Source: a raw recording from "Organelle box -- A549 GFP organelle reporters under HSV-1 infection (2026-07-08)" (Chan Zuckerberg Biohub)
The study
Live A549 human lung adenocarcinoma cells, each well carrying one GFP-tagged organelle marker, are left uninfected or given mCherry-tagged herpes simplex virus 1 at MOI 3 and imaged on a spinning-disk confocal.

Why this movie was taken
It is one field of a survey of organelles during infection; with this marker there are 21 infected fields (wells B5, C5) and 14 uninfected control fields (A5, D5). Nobody chose it for what it shows. This well received virus. Top left: GFP-tagged ATP1B3, a plasma-membrane marker, as a maximum projection that may not span the cells' whole depth. Top right: label-free phase, one plane. Bottom left: the virus's mCherry, which fills infected cells, one plane. Bottom right: Hoechst (DNA), one plane. There are 7 frames, at 0, 3, 6, 9, 12, 15 and 18 h after virus was added; 0.351 µm per pixel. Fluorescence is shown at gamma 0.7 with fixed contrast, and the brightest parts can saturate. Bleaching, drift and focus are uncorrected. Cells can move, divide or detach unseen between frames.

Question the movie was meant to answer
What, if anything, happens to the plasma-membrane marker, cell shape, nuclei and viral mCherry signal over 18 h after virus is added, compared with uninfected fields?

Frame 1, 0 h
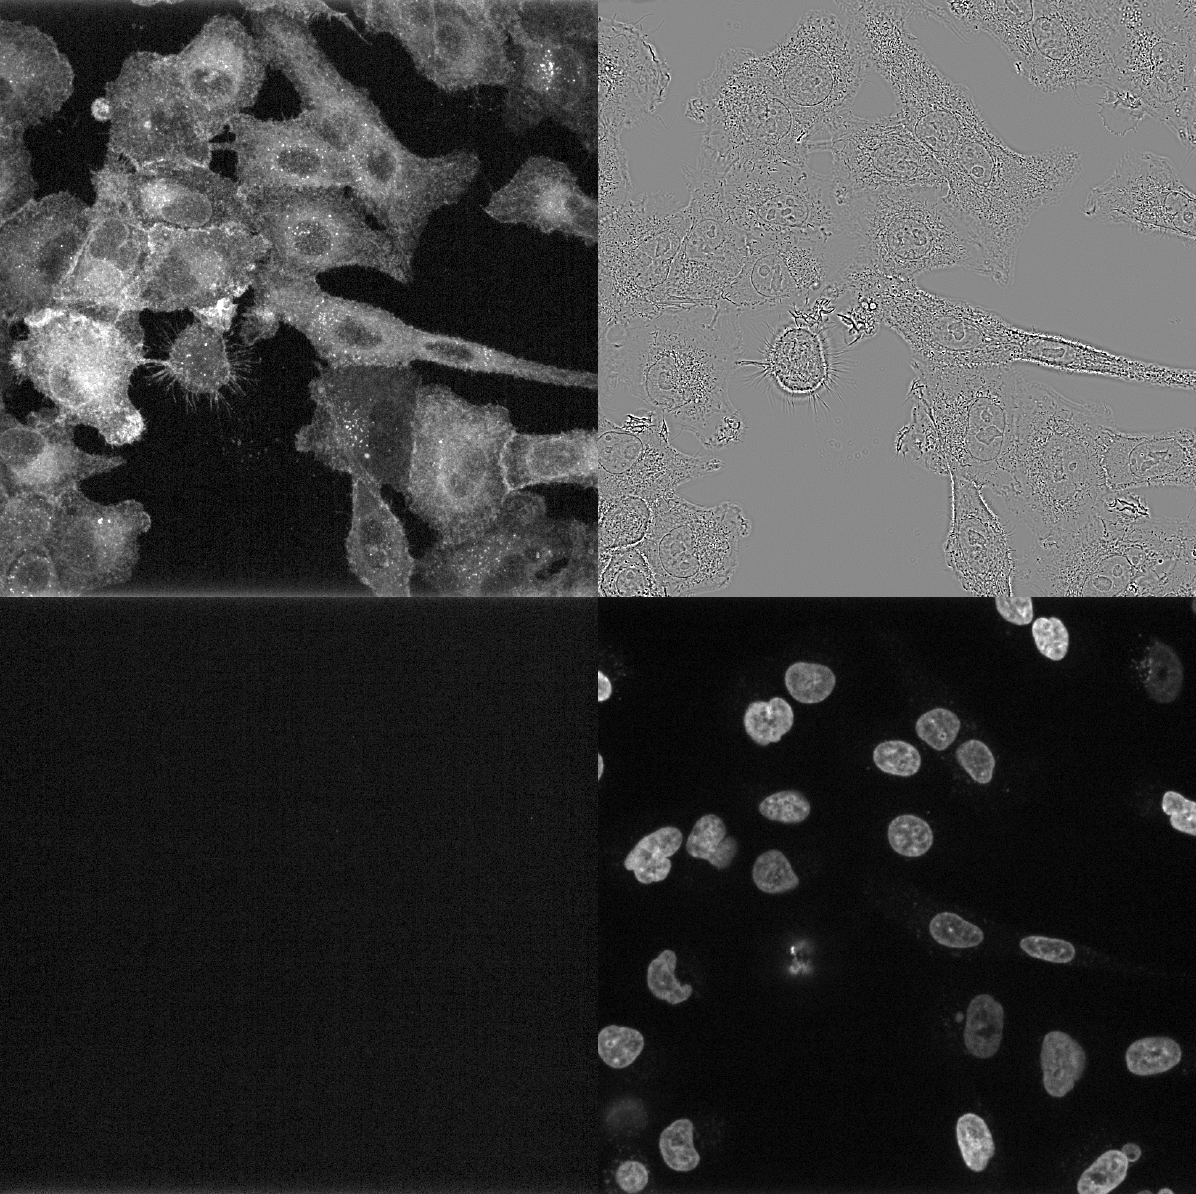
These A549 cells are lung epithelial tumour cells carrying GFP-tagged ATP1B3, the β3 subunit of the Na⁺/K⁺-ATPase. The β subunit pairs with the catalytic α subunit in the ER and escorts it through the Golgi to the surface, where the pump exports sodium, imports potassium and so helps set membrane potential and cell volume. HSV-1 enters by fusing its envelope with the plasma membrane or an endosome, then delivers its DNA to the nucleus. There it takes over transcription and replication and later draws on host membranes for envelopment and egress. The experiment asks whether the surface marker, cell shape and chromatin change as viral mCherry accumulates.

At 0 h no cell makes detectable mCherry, as expected before viral gene expression. Most cells are spread and adherent. ATP1B3 outlines many cell contacts and ruffled margins, and also lies in a perinuclear haze and puncta, probably secretory and endosomal pools, though the projection overlays surface and interior. Its level varies between cells. Most nuclei are smooth ovals with textured chromatin, some lobed or indented. One cell is already round, tethered by retraction fibres, with small, irregular DNA clumps; it could be mitotic or dying, and it is too early to blame the virus.

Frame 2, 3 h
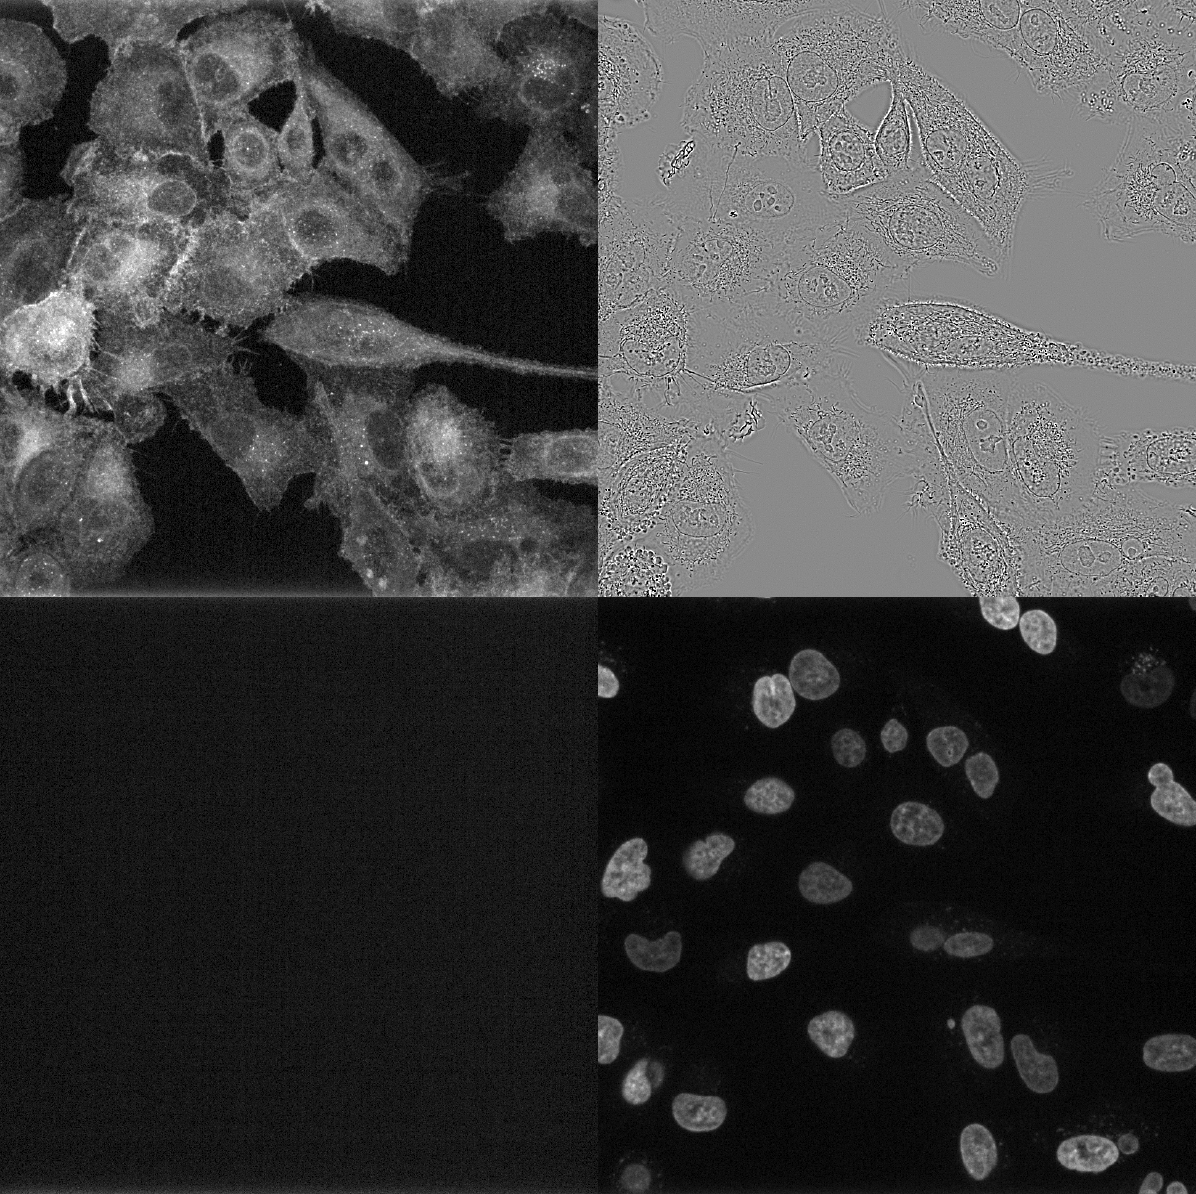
At 3 h the culture still behaves largely like growing, migrating epithelium, with no detectable viral mCherry. Cells even cover slightly more of the field than at 0 h, as uninfected fields do over the same interval. That does not mean cells are uninfected: in other work, HSV-1 genomes reach nuclei and immediate-early genes are transcribed within this window, but reporter protein must still be made and mature.

The rounded cell from 0 h was probably mitotic rather than dying, because two spread cells with intact nuclei now occupy its neighbourhood; immigration during the gap remains possible. In the upper cluster, two small nuclei in compact cells lie where one larger nucleus was, probably a second division. Such cells were presumably already committed to mitosis before viral proteins could interfere.

ATP1B3 still marks contacts, edges and perinuclear pools without a field-wide shift. The brightest cell, recognisable by its crescent nucleus, has withdrawn its broad margins, leaving ATP1B3-positive retraction fibres. The elongated body has thickened, and two nuclei that were about 34 µm apart now lie about 14 µm apart. This could be one contracting binucleate cell, or two overlapping cells that have piled together; ordinary motility could explain either. Chromatin mostly stays textured.

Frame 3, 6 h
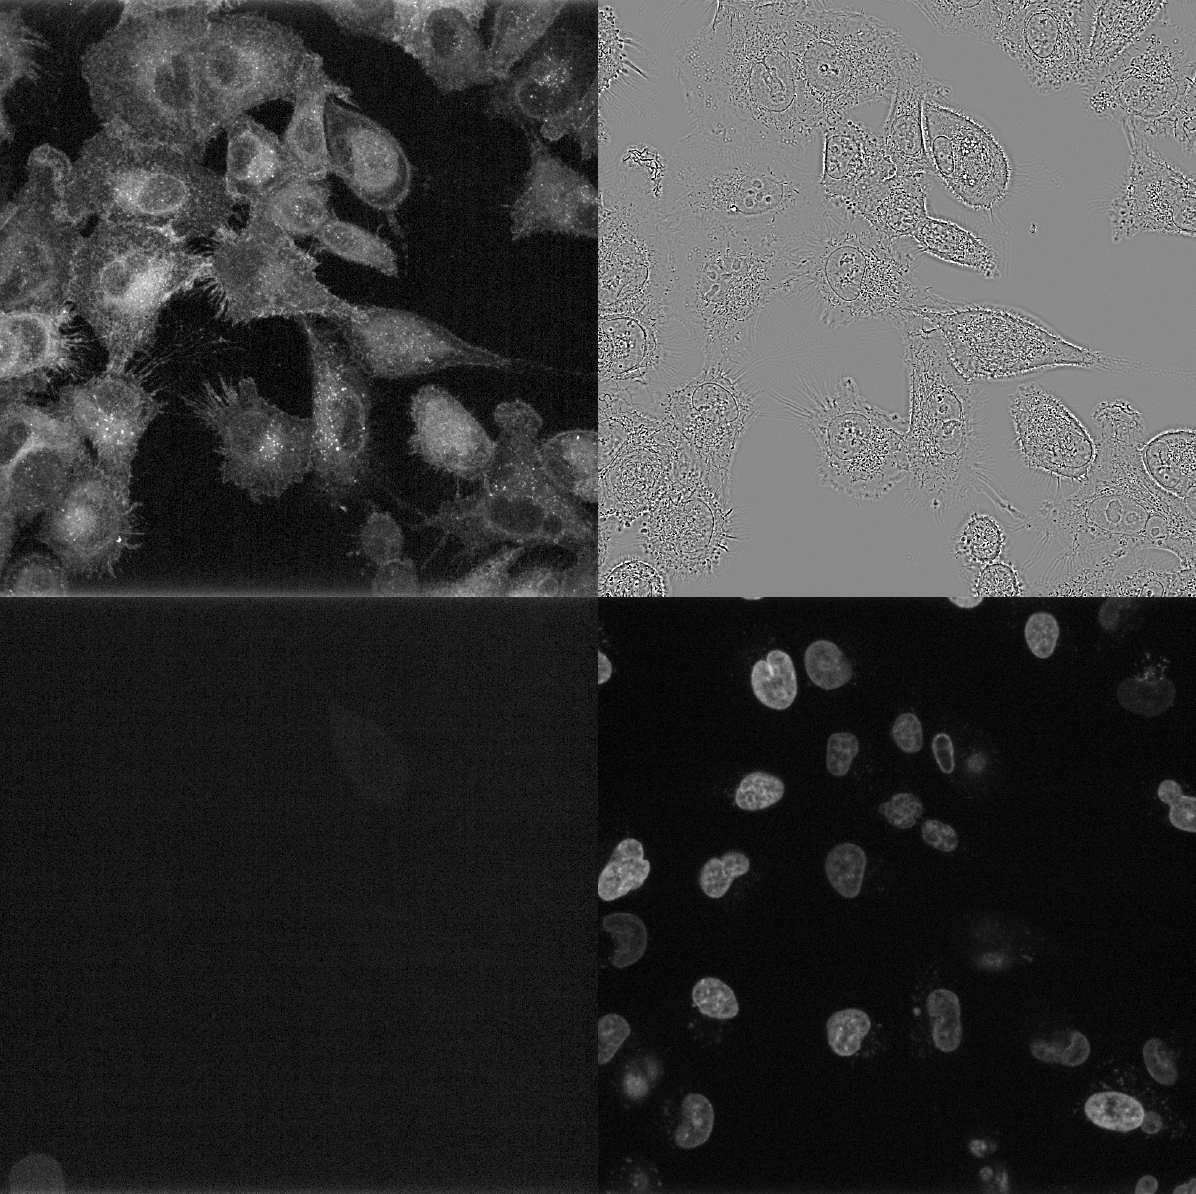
Viral protein is now reaching detectable levels in the first cells. mCherry faintly fills two of them: the binucleate cell beside the upper cluster, which has pulled in from a broad spread shape to a thick oval, and, more strongly, the compact rounded cell at the lower-left corner. In the binucleate cell, one nucleus has shrunk and its DNA now forms a rim around a dim interior. HSV-1 replication compartments are known to push host chromatin outward like this (PMC6832731), so viral DNA synthesis is probable, though Hoechst does not show it directly. The second nucleus is blurred, probably lifted out of the plane as the cell thickened.

One more cell has probably divided: below the binucleate cell, a large nucleus of about 220 µm² has been replaced by two textured nuclei of about 110 and 80 µm² in paired compact cells.

Retraction is wider than mCherry. Neighbours have narrowed, gaps have opened, and ATP1B3-positive fibres mark former footprints; the elongated cell has shortened its tail. Uninfected fields keep or gain cover over these hours, so ordinary motility is a poor explanation and infection below detection is more likely, with stress possible. Diffuse ATP1B3 has begun to fade somewhat more than in uninfected fields, so puncta stand out in several cells. Two small round cells with irregular DNA could be dividing or dying.

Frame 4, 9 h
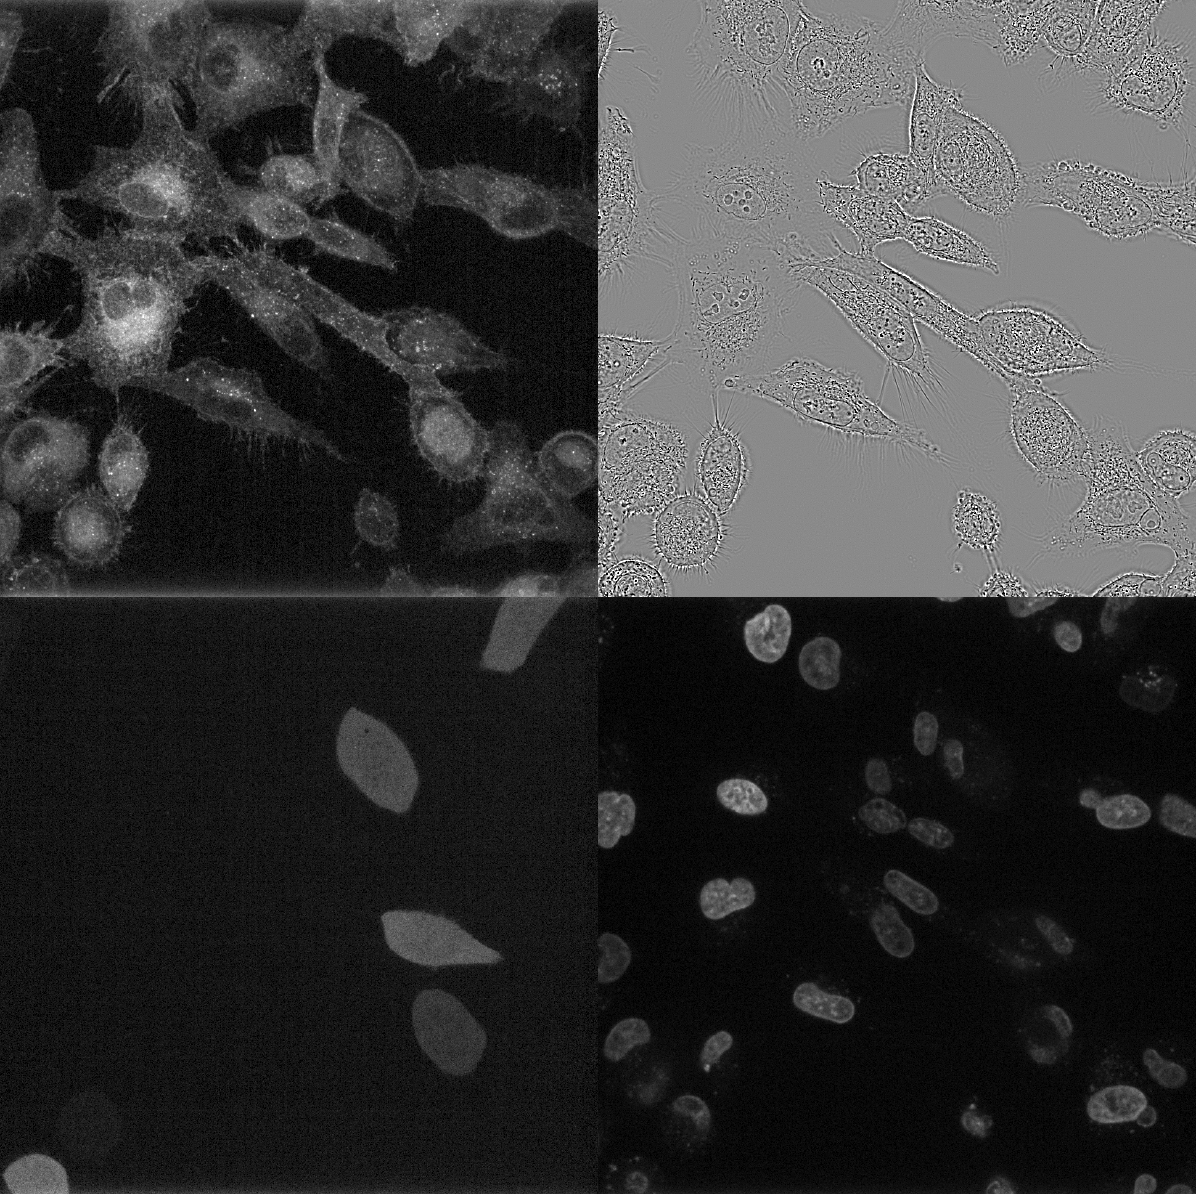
Viral protein is now accumulating quickly in a subset of cells, which are clearly out of step with the rest. mCherry has risen several-fold in the binucleate and lower-left corner cells and newly fills the elongated cell, the oval cell below it and one at the upper edge; a round lower-left cell and one at the upper-left margin are barely positive. The elongated and oval cells were already compact before they showed mCherry, which supports the earlier guess of infection below detection. The oval cell's DNA now lies in a peripheral rim and crescent, consistent with growing replication compartments.

Several mCherry-negative neighbours have also changed from broad polygons into narrow spindles or straps fringed with retraction fibres. Early infection that weakens adhesion is likely, because uninfected fields spread and close their gaps over the same hours. Many nuclear profiles have shrunk, partly perhaps because thickened cells lift and tilt their nuclei.

ATP1B3 still marks edges and perinuclear pools, but its level per cell area is now about 45% below 0 h, against roughly 15–20% in uninfected fields. The fall is similar in positive and negative cells, so marker loss, like retraction, runs ahead of visible reporter.

One small round cell still has clumped DNA and has not respread, making ordinary mitosis less likely.

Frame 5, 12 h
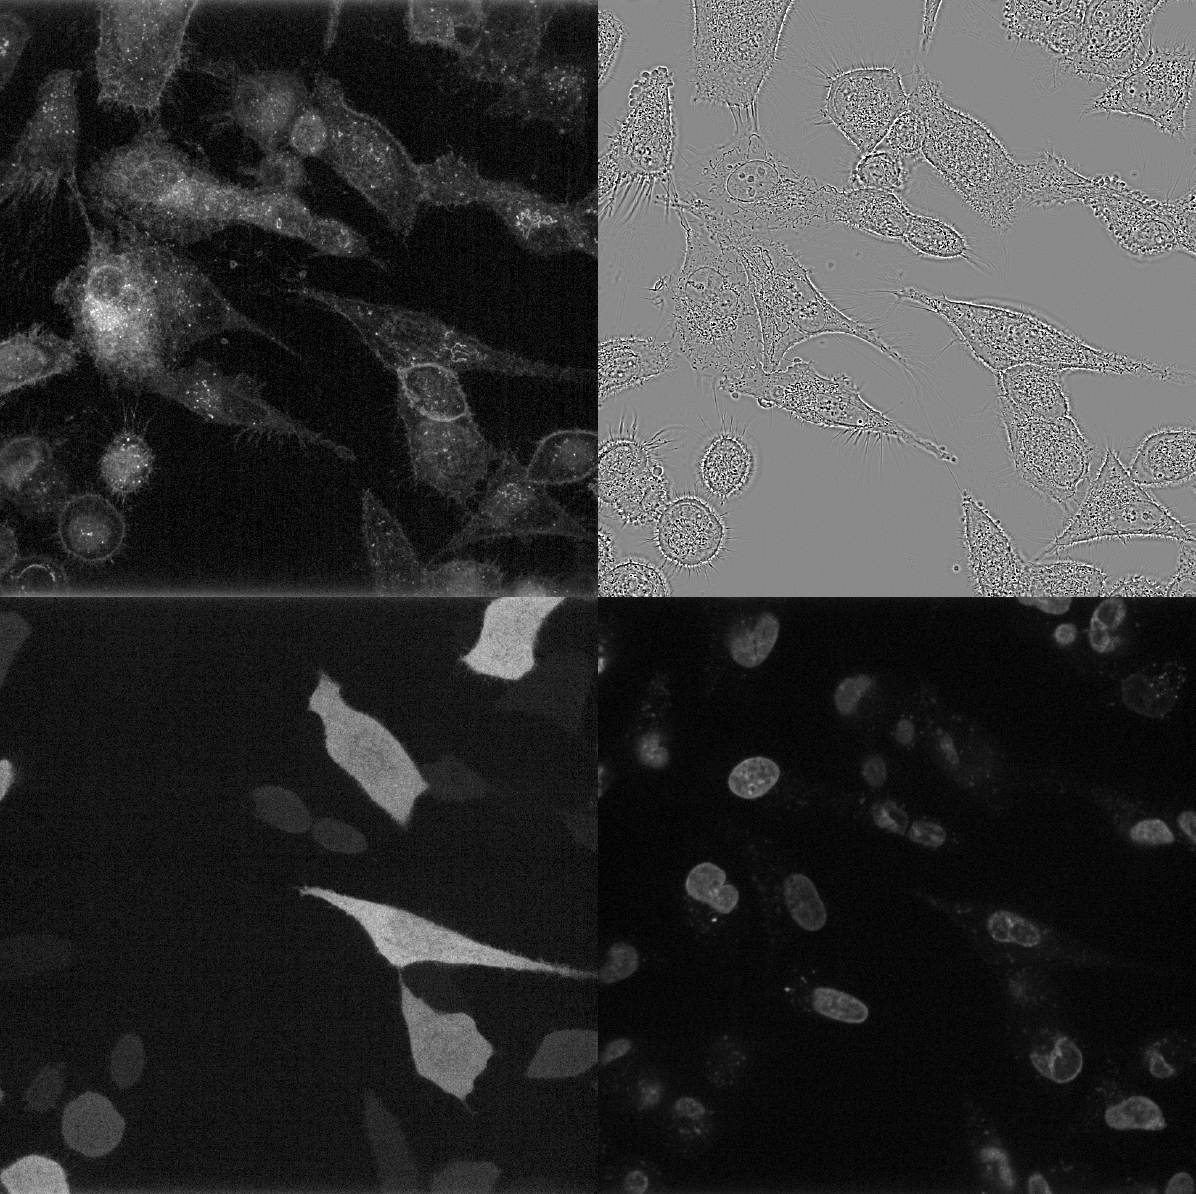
Reporter expression is now switching on in staggered waves across the population, and viral protein keeps building in the first cohort; late starters could be slow primary infections as well as second-round ones. mCherry has risen sharply in the binucleate, elongated, oval and upper-edge cells, while many others, including the paired compact cells in the upper cluster, are now faintly positive. Those two are probably sisters from the recent division and have come on together at nearly the same level. Their DNA is coarsening around dim patches, most clearly in one of them, so chromatin remodelling, probably from replication compartments, is under way while the reporter is still weak. The elongated cell's nucleus shows a rim crossed by a septum.

Retraction is not one-way. The elongated cell has extended two long processes, and the binucleate and oval cells have become angular; viral remodelling of actin and adhesion is possible. Lower-left positive cells remain round.

ATP1B3 persists at edges but also forms coarse, ring-like perinuclear structures in the elongated cell, perhaps swollen endosomes or fragmented Golgi. The cell with most ATP1B3 now, marked by a bilobed nucleus, is mCherry-negative with textured chromatin. The crescent-nucleus cell that was brightest at 0 and 3 h has lost most of its signal and is now faintly mCherry-positive at the left margin.

A spread, faintly positive cell now occupies the clumped-DNA cell's site; respreading or replacement is possible, so its death is unproven.

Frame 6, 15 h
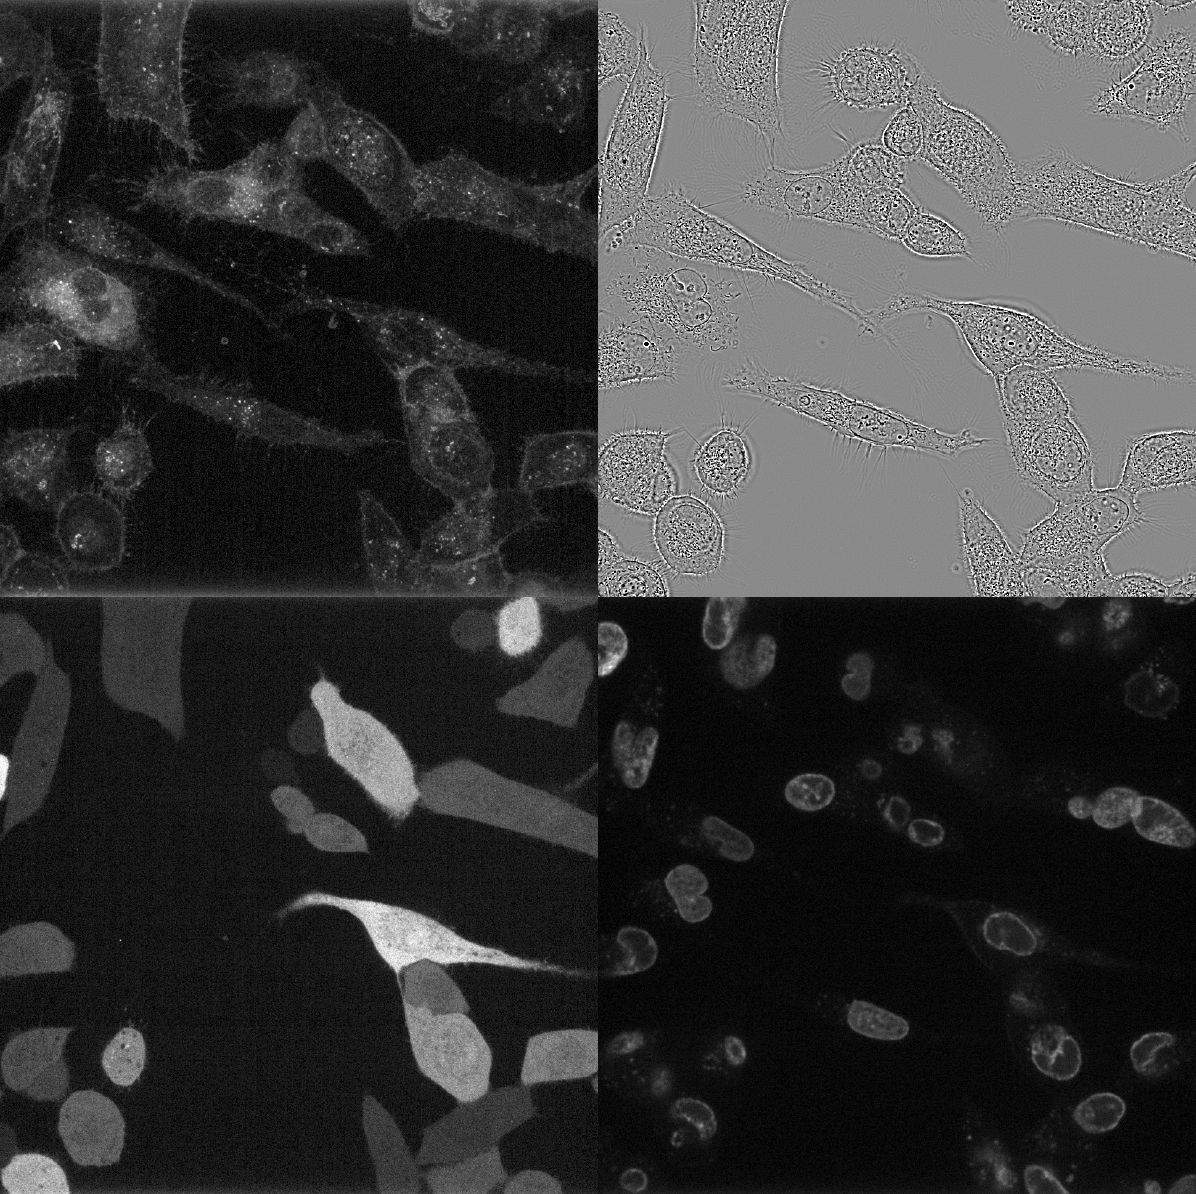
Viral protein is now detectable in most cells, about 70% of the cell-covered area against some 40% at 12 h, including ones that kept a broad shape, so rounding is not required for expression. The wide cell at the upper edge and a strap-like cell at the left margin are newly mCherry-positive. Other left-margin cells, faint at 12 h, have brightened, among them the crescent-nucleus cell that began with the most ATP1B3. The compact pair, and the small cell wedged between the elongated and oval cells, are clearly brighter.

Chromatin is pushed into smooth rims or crescents in more nuclei. The elongated cell's nucleus has lost its internal septum and its profile has grown from about 170 to 250 µm², consistent with expanding replication compartments; nuclei also enlarge late in HSV-1 infection of other cell types (PMC6832731). A spread upper-cluster cell already has a clear rim while still mCherry-negative. One early-positive upper-edge cell has rounded up, while the elongated cell keeps its processes. The small round lower-left cell has mCherry-excluding holes, probably vacuoles, and a few bright mCherry specks.

ATP1B3's coarse rings in the elongated cell have given way to scattered puncta, so that reorganisation was transient. The wedged cell's bright outline has faded somewhat, though focus could contribute. The bilobed-nucleus cell, still brightest for ATP1B3, remains mCherry-negative with textured chromatin, yet it has contracted and dimmed, and its triangular neighbour has pulled away as a spindle.

